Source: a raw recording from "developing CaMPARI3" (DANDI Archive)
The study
CaMPARI is a fluorescent calcium sensor that violet light converts permanently from green to red while calcium is high. Its fluorescence also dims reversibly when it binds calcium. To develop CaMPARI3, the authors expressed CaMPARI1 and candidate variants in mice with viral vectors and compared them by two-photon imaging of the living visual cortex.

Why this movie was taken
It is one of many recordings made to compare variants. Living mouse phpV12-1 expresses CaMPARI1 variant 12 after retro-orbital injection of a PHP.N-capsid virus. It was filmed during visual stimulation (type and timing not stored), at 950 nm, 90 µm deep by the recording's name. Left: fluorescence; active neurons should get darker. Right: same area, fall below each pixel's 85th percentile in this clip, in noise units (1 black, 10 white), so a calcium rise lights up. The clip has 150 frames over 59.6 s, 12 raw frames averaged per frame (0.4 s), smoothed in time and space. It is a 172x172 px crop of a 512x512 field, enlarged 2-fold; scale unknown. Crop and excerpt were placed to include the clearest local dip in the authors' traces, so this is not a random sample. Contrast is fixed; no motion or bleaching was corrected. Faint flickering mottle is noise; movement, bleaching, stray light or vessel shadows can also show.

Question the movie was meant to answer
Does the sensor's fluorescence change in the cortex during the recording, and if so where, when and for how long?

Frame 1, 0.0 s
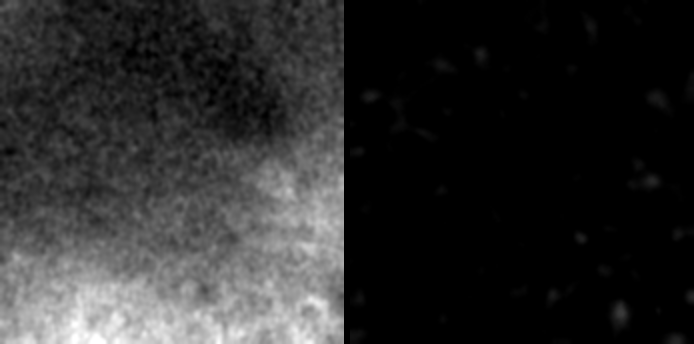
At 90 µm below the surface, this patch of visual cortex probably lies in layer 1 or close to its border with layer 2, where dendrites and axons form a dense neuropil around scattered cell bodies. The virus has made these cells produce CaMPARI1 variant 12, a calmodulin-based sensor built on a photoconvertible fluorescent protein. When a neuron fires, voltage-gated channels admit calcium, calmodulin binds it and the unconverted protein dims; pumps and exchangers then clear the calcium and fluorescence recovers. The recording asks whether activity during visual stimulation produces such dips, and whether they stay within single cells or spread through the neuropil.

Sensor signal is strongest in the lower tissue, where a small ring with a dark centre is probably a neuron holding sensor in its cytoplasm but not its nucleus. The dark zone above could be a vessel shadow, weak expression or uneven depth, so its darkness alone does not mean high calcium.

The tissue now looks close to its low-calcium baseline: the fall map is almost black, with only faint scattered specks, the clearest near the ring-shaped cell, and none stands clear of noise. Sparse subthreshold or weak activity could still be hidden.

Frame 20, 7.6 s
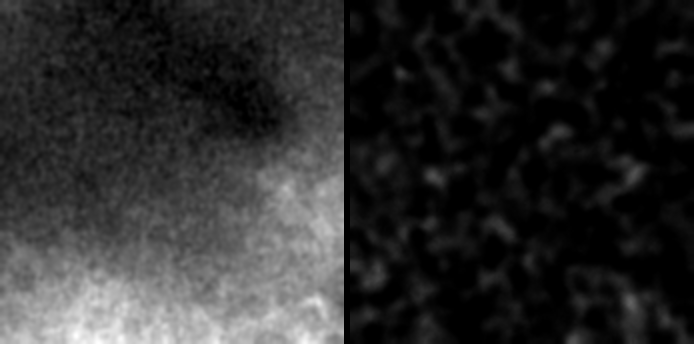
No neuron shows a clear calcium transient here; instead, the whole field dims very slightly. Faint fall signal comes and goes, dropping back at 4.0 s, then becomes denser from about 5 s across both the sensor-rich lower tissue and the poorly labelled dark zone, yet stays low on the noise scale. Weak, asynchronous calcium entry into many axons and dendrites would lower fluorescence most where sensor is plentiful. So would bleaching or light-driven switching of the Eos-derived fluorophore (known from related proteins). But the dark tissue loses almost as much light as the brightest. A small loss of background light that does not come from the sensor, such as stray light or a detector offset, therefore fits better.

Patches beside the ring-shaped cell change shape between frames and match no soma or process, so I would not call them activity. The cell's ring now shows mainly as a bright arc, probably through noise or slight movement in depth, making its identity as a neuron less certain.

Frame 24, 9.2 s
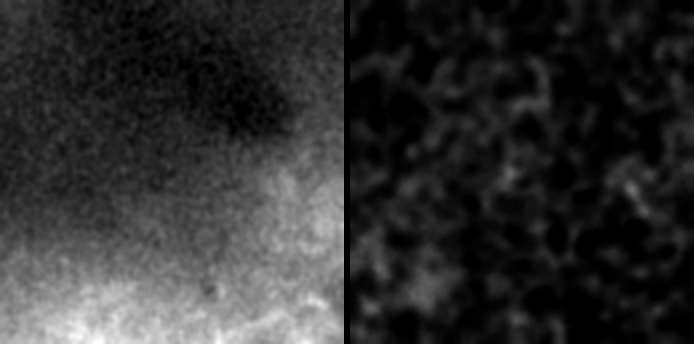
The lower-left neuropil now dims more than the tissue around it, on top of the weak field-wide dimming. A faint fall patch there persists from 8.0 s and spreads and strengthens to 9.2 s, when the neuropil has lost about twice as much light as other tissue. Calcium entering many fine axons and dendrites could do this, and no single soma or process stands out within the patch.

Sideways brain movement is an unlikely cause. The labelled structures stay within about half a pixel of their mean position, a tiny fraction of a soma's width, so even this steep brightness gradient would change little. A small shift in depth, from breathing or posture, is harder to exclude: the bright arch at the presumed cell flattens into a short streak and a thin process beside it becomes easier to follow. The small dark spot in the labelled tissue, probably an unlabelled profile such as a capillary or nucleus, weakens near 8.0 s and is clear again by 9.2 s. It was already present at the start, so it has not newly entered focus.

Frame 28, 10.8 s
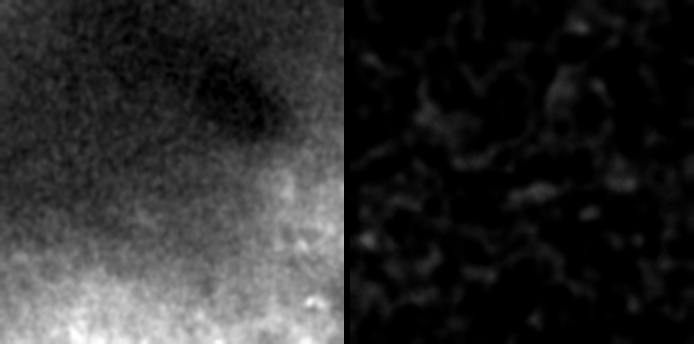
The lower-left neuropil is recovering, but only about halfway to its upper level. Its patch holds until about 9.6 s, breaks up, and by 10.8 s still keeps nearly half of its peak fall signal, while weaker fall signal also thins across the rest of the field. If calcium had entered fine axons and dendrites, pumps could be removing it now; a shared change in light and a small local shift in depth could also do this.

The presumed cell's streak becomes a compact arch again and the thin process beside it is lost, which allows for slight refocusing. However, the small dark spot only weakens and the labelled structures stay in register, so evidence for movement remains thin.

The rebound argues against permanent bleaching as the main cause of the dimming, though reversible switching of the fluorophore remains possible. A few faint patches persist near the edge of the labelled tissue, but none outlines a soma or process, so no neuron is clearly active.

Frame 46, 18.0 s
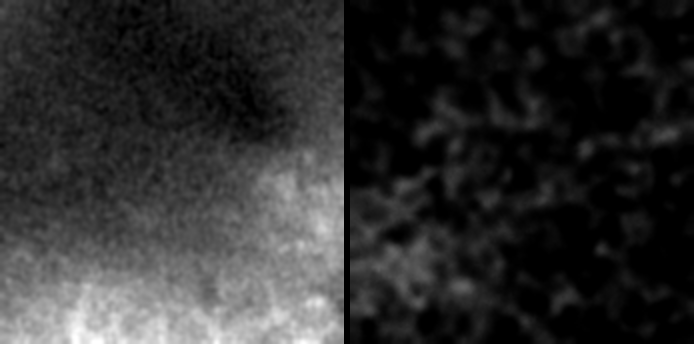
The neuropil returns to its brightest, probably low-calcium state and then starts to dim again in the lower left, where it also dimmed around 9 s. The recovery was not smooth: weak fall signal thickens across the whole field at 12.0 s, thins by 13.2 s and is nearly gone at 14.4 s, even in the dark zone. Such a full rebound argues further against permanent bleaching.

In the bright phase, two faint rings with dark centres are visible in the lower-left tissue, probably neuronal somata with sensor in their cytoplasm but not their nuclei. The patch is therefore not pure neuropil. Fall signal starts to grow there from about 16 s, and by 18.0 s it covers a broad area, about three times as deep as the dimming elsewhere. Repeated calcium entry into local axons, dendrites and perhaps these cells, possibly driven by the stimulus, could do this. Sideways movement is too small to explain it; a local depth shift is not excluded. The small dark spot keeps a similar contrast throughout. The ring-shaped cell at the opposite side changes shape without a matching fall, so no single soma is clearly active.

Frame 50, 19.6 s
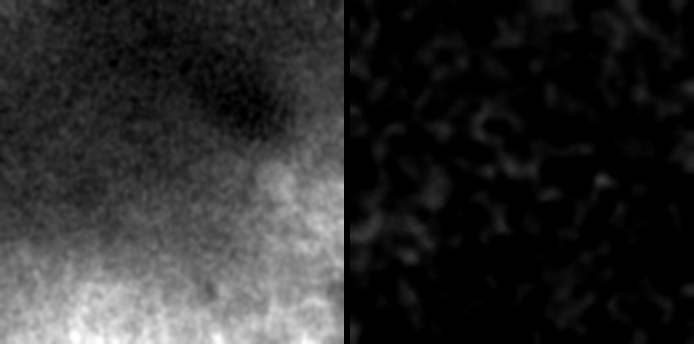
The lower-left neuropil recovers, ending its second local dimming after roughly 3.5 s. The fall patch is still broad at 18.4 s, breaks into islands by 18.8 s, and leaves only faint remnants toward its outer side by 19.6 s. If calcium had entered many fine axons and dendrites, pumps clearing it and the sensor releasing calcium could produce this fade. Yet the fall signal loses about two thirds of its depth within some 1.6 s. That is quick for parent CaMPARI1, which releases calcium with a half-time near 2.4 s (PMC6202339); variant 12 may differ, or part of the dip is not calcium.

The rest of the field, including the poorly labelled dark zone, dims and recovers far less, so a field-wide change in light cannot be the main cause. What remains is a local response or a local change of focus. The repeat could mean either recurring input or recurring movement.

The small dark spot keeps its contrast as the fall signal disappears, supporting an unlabelled profile rather than an active cell. No soma or process dims distinctly.

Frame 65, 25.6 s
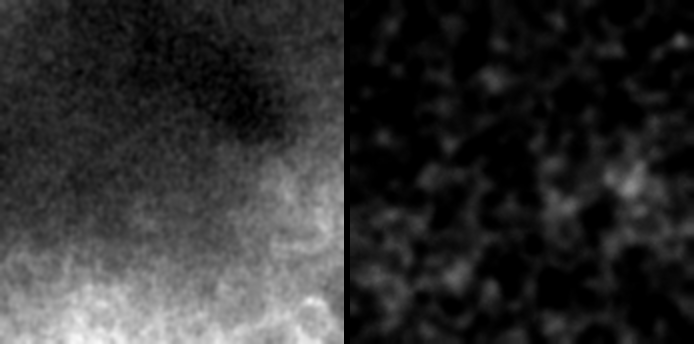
The neuropil stays near its brightest, probably low-calcium state from about 20.8 to 24.0 s, then the labelled tissue beside the dark zone dims. A soft, sensor-rich blob there starts to fade at about 24.4 s; weak fall patches gather over and around it at 24.8 s; by 25.6 s they have strengthened and spread, and the lower-left neuropil and, more faintly, the dark zone have joined. The strongest patch overlies the blob, the clearest local fall so far. Calcium entering that profile and the axons and dendrites around it could cause this.

A small depth shift may accompany it: at 25.6 s the presumed neuron reappears as a sharp ring and a curved process emerges nearby. But the small dark spot keeps its contrast, and similar sharpening at 23.6 s brought little fall, so refocusing alone is a weak explanation. In other work on mouse cortex, somata about 10 µm across change brightness relatively little with focus shifts of a few micrometres (PMC7318612). The returning ring makes that cell's identity as a neuron firmer again, but it shows no matching fall, so it is not clearly active.

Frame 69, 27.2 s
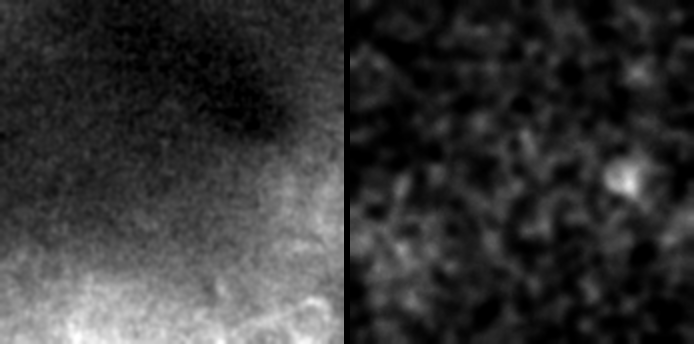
A soma-sized profile beside the dark zone is now probably taking up calcium, the first convincing candidate for a single active cell. The irregular fall patch over the soft blob stays in place through five successive frames, rounds up by 26.4 s and keeps strengthening to 27.2 s, well above the patches around it, while the blob fades. By then it has lost about 10% of its raw brightness, against about 4% around it. A climb that began near 24.4 s and has lasted almost 3 s would fit repeated firing, with calcium entering faster than pumps remove it, although smoothing blurs the onset. The profile is about as wide as the ring-shaped cell, so it is probably a soma, with overlapping dendrites less likely.

The ring-shaped cell, the small dark spot and the processes nearby keep their form as this dip deepens, so the blob has probably not simply left focus. By 27.2 s weak fall also thickens across the field, including the dark zone, so a shared non-calcium dimming probably adds to it. The ring-shaped cell shows no matching fall.

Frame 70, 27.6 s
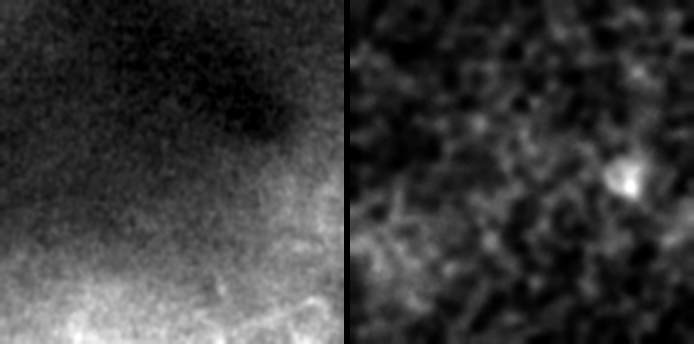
The candidate cell beside the dark zone is probably still gaining calcium. Its fall signal strengthens again, to the top of the noise scale at its brightest point, while its outline hardly changes. A signal that deepens within a fixed, soma-sized boundary fits calcium building up inside one membrane-bound compartment, with entry still outpacing pumps, better than tissue sliding sideways, which should displace its edges. A shift in depth could still contribute.

The fall is strongest on the side away from the dark zone. Sensor-rich cytoplasm beside a sensor-poor nucleus could explain this, as could a dendrite overlapping the soma, but both are guesses at this resolution.

Fall signal also thickens across the field and most clearly in the lower-left neuropil, where it is now deeper than at 9 or 18 s, though still well below the dip in this cell. That patch and the cell may share an input, or part of both may be a common change in light. The ring-shaped cell dims only as much as the field around it.

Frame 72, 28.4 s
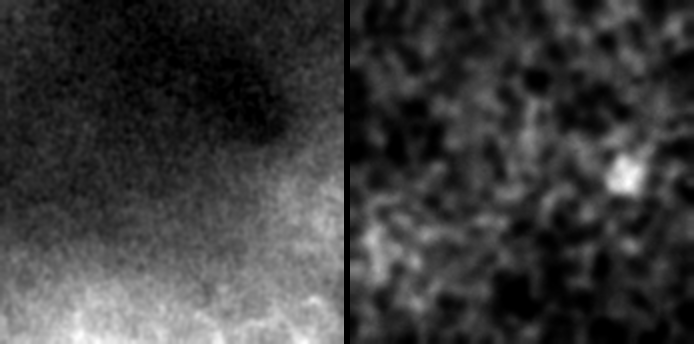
The candidate cell's calcium probably reaches its peak here, with entry and removal briefly balanced. Its fall signal fills out across the whole profile at 28.0 s, then stays strong at 28.4 s with a slight easing no larger than frame-to-frame noise, so recovery has not clearly begun. At the peak the cell is about 12% dimmer in raw brightness, against some 5% in the tissue around it. Continued firing could hold it there, as could slow calcium release from the sensor.

The dip is now nearly even across the profile, so the off-centre maximum I linked to a nucleus or overlapping dendrite was probably partly noise. Evenness fits calcium having spread throughout one compartment, though smoothing would also help to even it out.

The lower-left neuropil also reaches its deepest dip so far at 28.0 s, so the cell is not the only tissue changing. The strong, compact dip nevertheless remains local to the cell: the ring-shaped cell, the processes near it and the small dark spot keep their form, which argues against a large change in focus.

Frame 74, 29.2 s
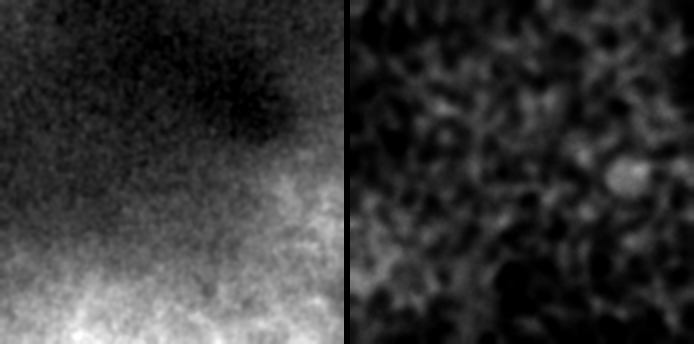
The candidate cell is probably now clearing its calcium, so firing has likely slowed or stopped and removal by pumps and exchangers exceeds entry. Its fall signal weakens at 28.8 s and drops to a moderate level by 29.2 s, fading in place as a compact, rounded profile. That fits calcium declining within one soma-sized compartment as the sensor releases it and brightens again. Recovery is incomplete, but relative to its surroundings the dip has shrunk from about 8% to 5% in 0.8 s, faster than its climb of more than 3 s, although smoothing blurs both.

Fall signal also thins in the lower-left neuropil and slightly across the field, so part of the rebound is probably shared and not calcium. The candidate loses more than its surroundings, supporting an additional local recovery. The dark zone changes little at its tip, where a shared change in light should also have shown. The ring-shaped cell still shows no clear dip.

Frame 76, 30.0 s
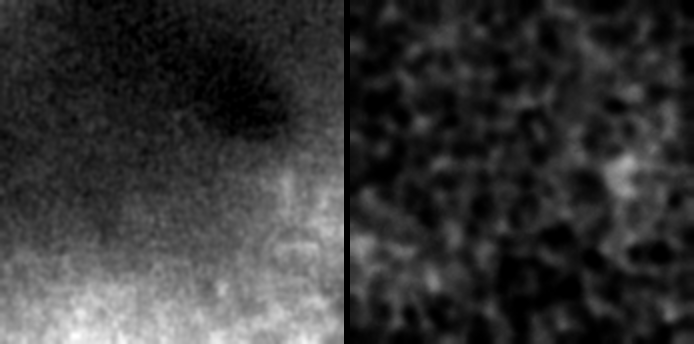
The candidate cell probably still holds calcium, and its recovery has slowed. Relative to its surroundings the dip eases only from about 5% at 29.2 s to 4% at 30.0 s. A lasting rise in calcium could do this, as could slow release from the sensor: parent CaMPARI1 lets calcium go with a half-time near 2.4 s (PMC6202339), though variant 12's rate is not given here.

The absolute fall signal even rises slightly at 30.0 s, because a second weak dimming spreads through the field, reaching the dark zone and the ring-shaped cell. It masks the cell's own recovery and is unlikely to be calcium, since the dark zone has little sensor.

The side of the cell away from the dark zone begins to recover and stands out as an upright band, while the nearer side stays dim as an irregular remnant. Uneven clearance, an overlapping process or noise could explain this. The tissue has moved sideways by less than half a pixel, so displacement is an unlikely cause, although a slight change of focus remains possible.

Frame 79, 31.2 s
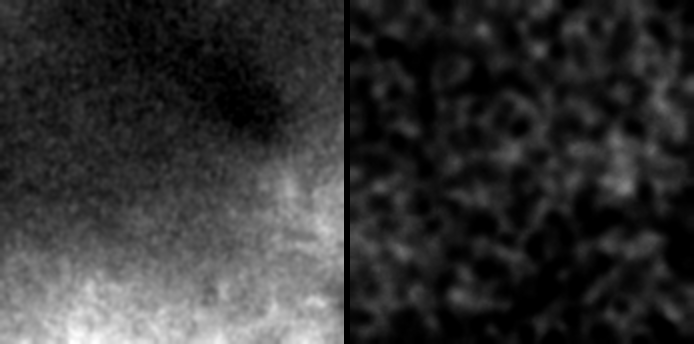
The candidate cell is still recovering, with about half of its local dip left. Its fall signal holds at 30.4 s, narrows by 30.8 s and leaves only a weak patch on the side toward the dark zone at 31.2 s. But fall signal thins across the field from 30.8 s too, so much of this fading is shared: relative to its surroundings the cell stays about 4% dim, much as at 29.6 s. After the quick first recovery, calcium or sensor-bound calcium thus lingers in a slow tail, compatible with slow calcium removal after a burst of firing or slow sensor release.

The soft blob brightens and rounds out again where the upright band stood at 30.0 s, so that band was the cell's recovering side.

A weak patch over the ring-shaped cell fades along with the shared dimming by 31.2 s. It is only slightly deeper than the field's fall, so I would not call it firing. The lower-left neuropil also recovers, so part of the rebound is common to the whole field.

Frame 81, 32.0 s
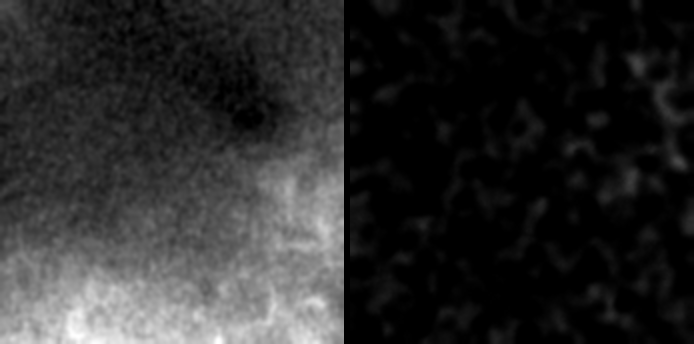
The candidate cell is now approaching its resting calcium level, but a small local dip remains. Its fall signal shrinks to a thin remnant while its blob becomes visible again on the fluorescence side. Relative to its surroundings it is still about 3% dim, somewhat less than half of its peak, so the end of the one strong local dip is near but not complete.

Much of this last change is not specific to that cell. Fall signal drops across the whole field within 0.8 s, including in the dark zone, where little sensor is available to report calcium. A shared rebound in light explains this better than many cells clearing calcium together. The cell recovers somewhat more than the tissue around it, so its own slow clearance continues underneath.

The lower-left neuropil also returns almost to its upper level within about a second, faster than parent CaMPARI1 usually releases calcium (half-time near 2.4 s, PMC6202339), which favours a shared, non-calcium part there. The ring-shaped cell shows no dip of its own.

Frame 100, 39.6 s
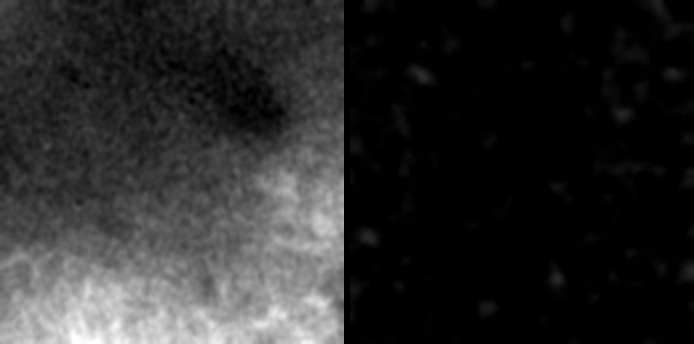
The candidate cell completes its recovery and stays near resting calcium, with no second strong burst. Its local dip is down to the noise by about 33 s; a weak fall patch on its lower flank at 33.2 s is gone by 34.4 s. From 36 to 39 s the cell dims a little more than its surroundings, too weakly to call firing.

The tissue goes through another shared, reversible dimming. Weak, shifting fall signal covers much of the field at 36.0 s, persists through 38.4 s and almost vanishes by 39.6 s. The poorly labelled dark zone loses as much light as the brightest tissue, the opposite of what widespread calcium entry, bleaching or a change in laser power should produce. A small change in background light, perhaps leaking from the visual stimulus, could do this. The lower-left neuropil dims somewhat more than the rest from about 36 s and recovers by 39 s, a weak local addition.

The ring-shaped cell's arch and the small dark spot stay recognisable during the dimming, so no large change in focus goes with it.

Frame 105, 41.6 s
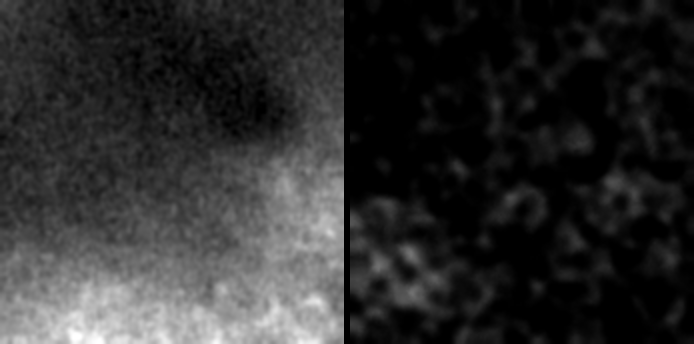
The lower-left neuropil dims again, about three times as deeply as the surrounding tissue. The field is near its brightest at 40.0 s. Weak fall patches gather in that neuropil and in the labelled tissue beside the candidate cell by 40.8 s, then strengthen in the lower left through 41.6 s, while other tissue, including part of the dark zone, joins faintly.

This local start could reflect recurring synaptic input. In other recordings from mouse visual cortex, neuropil patches respond to gratings more reliably than nearby somata (PMC5519560), so such a response is plausible. The sensor-rich tissue's upper border seems to recede, but that follows from local dimming itself: the other labelled structures stay within half a pixel, and the dark zone's tip keeps its position. Sideways movement is therefore too small. A depth shift could still contribute, since fine threads blur, although the ring-shaped cell and the small dark spot keep their form. The brightest neuropil below dims much less, so the background-light change I proposed at 39.6 s cannot be the main cause here.

The candidate cell's blob fades under weak, irregular patches, unlike its earlier compact dip, so renewed firing is not established.

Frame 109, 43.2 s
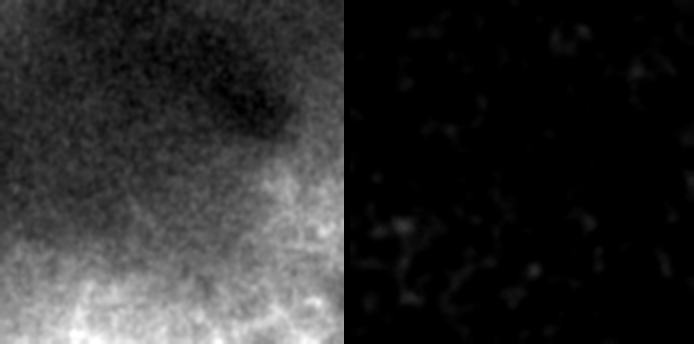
The lower-left neuropil recovers, ending another weak dimming of about 2 s. Its fall patches hold their places through 42.0 s, fade through 42.4 and 42.8 s, and leave only thin remnants at 43.2 s. Fall signal elsewhere, including the dark zone, is already sparse by 42.4 s.

The patch outlasts the shared dimming and was several times deeper, so it is not simply a stronger version of a field-wide change in light. Lingering calcium in local axons and dendrites, or in the two ring-shaped cells among them, could explain this. Yet the dip is again gone within about 1.5 s of its peak, quick for a sensor related to CaMPARI1, so a local change in focus is not excluded. By 43.2 s fine threads reappear in the neuropil and the curved process beside the ring-shaped cell is traceable, which is compatible with slight refocusing; returning fluorescence would also make them easier to see.

The candidate cell's blob brightens again as the weak patches around it vanish, so that fading was mostly shared with its surroundings and does not show renewed firing.

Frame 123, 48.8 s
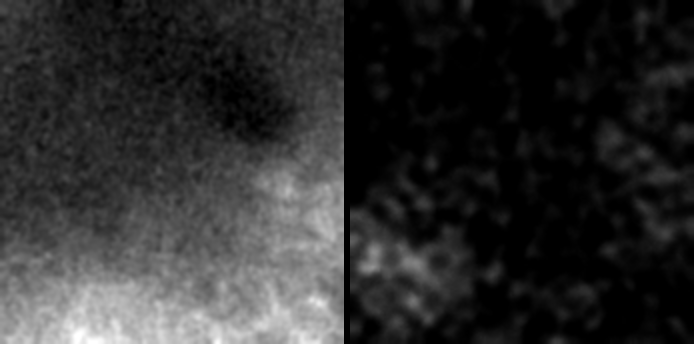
The lower-left neuropil dims again, as it did near 9, 18, 28, 37 and 42 s. After a bright phase at 43.2 to 44.0 s, faint fall signal scatters across the field, including the dark zone. From 46.8 s it grows in that neuropil, and by 48.8 s it is strong there and has formed a second band beside the dark zone's tip.

The dark zone's core and much of the brightest neuropil stay quieter, so this is not a field-wide change in light. Calcium entering local axons and dendrites could cause it. Sideways movement stays near half a pixel, too little to dim tissue this much; the small dark spot is still present, only weaker, so a slight depth shift remains possible. The local dips are separated by anything from about 5 to 10 s, so they do not follow a steady rhythm that could be matched to a stimulus, whose timing is unknown in any case.

The candidate cell's blob stays distinct without a compact dip, so it has probably not fired another strong burst.

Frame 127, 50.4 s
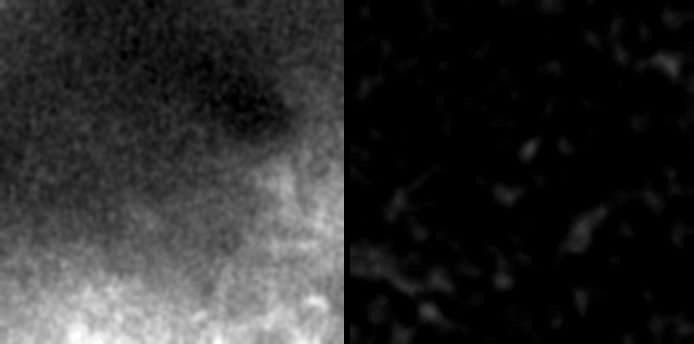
The lower-left neuropil recovers from its latest dimming after about 3 s. Its fall signal holds through 49.2 s, weakens by 49.6 s and shrinks by 50.4 s to a thin strip along the border of the brightest tissue. The band beside the dark zone's tip fades too. Clearance from fine axons and dendrites could produce this, but the local dip loses about two thirds of its depth in some 1.2 s, quick against parent CaMPARI1's release half-time of about 2.4 s (PMC6202339). Either variant 12 releases calcium faster, or a small shift in focus contributes. The ring-shaped cell and the small dark spot look much the same as during the dip, so evidence for refocusing is weak.

Between the candidate cell and the ring-shaped cell, a weak, slanted fall patch appears at 49.6 s and persists, broadening, to 50.4 s. A dendrite taking up calcium is possible, but the tissue there looks locally dark, so an unlabelled profile coming into view, or noise, is at least as likely. The candidate's blob lengthens without a compact dip, so a second burst is not evident.

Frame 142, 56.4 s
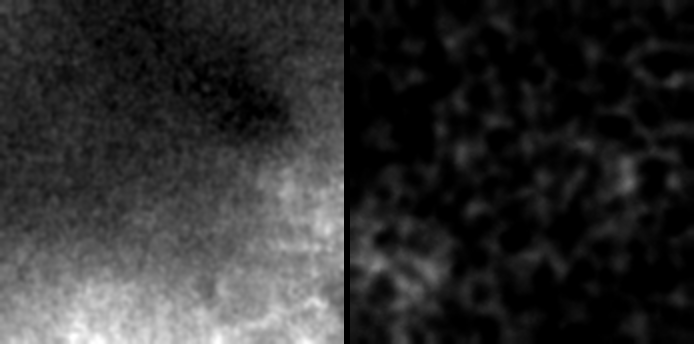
The lower-left neuropil dims again, building over roughly 3 s rather than abruptly. The field first returns close to its upper level at 51.2 s, and weak fall scatters across it from 52.4 s without fully clearing. Fall signal in that neuropil grows from about 54 s and strengthens clearly by 56.4 s, about twice the field's level. Synaptic input could raise calcium in its axons and dendrites, but a slight change of focus remains possible: the ring-shaped cell's arch flattens again into a streak joined to a thin process, as at 9.2 s. Weak fall also reaches the dark zone, so part of the dimming is shared.

The candidate cell dims again too. A narrow fall patch overlies its blob from about 55 s and strengthens to 56.4 s, when the cell is some 3 to 4% dimmer than its surroundings. That is only about half of the 28 s dip and less compact, but above the usual fluctuation of this cell, so a small calcium rise is a fair guess rather than a clear second burst.

The slanted patch near the ring-shaped cell is gone by 51.2 s, too brief and weak to identify a dendrite.

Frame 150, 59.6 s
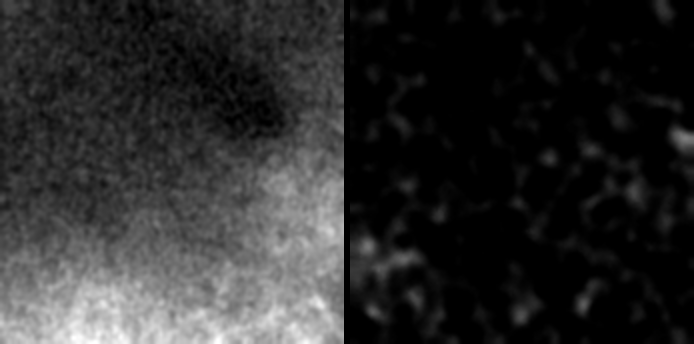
The lower-left neuropil recovers only partly before the clip ends. Its fall signal peaks near 56.8 s, contracts to a compact remnant by 58.0 s and still keeps about half its depth at 59.2 s, while the rest of the field is back near its upper level. The remnant is therefore local. Calcium lingering in fine axons and dendrites would fit such a slower tail, although a small change of focus is not excluded: the ring-shaped cell's arch, the thin process near it and the small dark spot are clear during this recovery.

The candidate cell's weaker dip rounds up at 56.8 s, when it is about 4% dimmer than its surroundings, fades by 57.6 s and is gone by about 58.4 s as its blob becomes clearer. A compact dip about half the size of the earlier one, lasting some 3 to 4 s, could be a smaller calcium rise in the same cell. Shared dimming adds to it, so confidence is low.

At 59.6 s scattered patches return as the arch and dark spot blur. The smoothing has fewer frames to average at the clip's end, so these are not good evidence of firing. Only the dip from about 24.5 to 32 s remains a convincing candidate for strong, local neuronal activity.

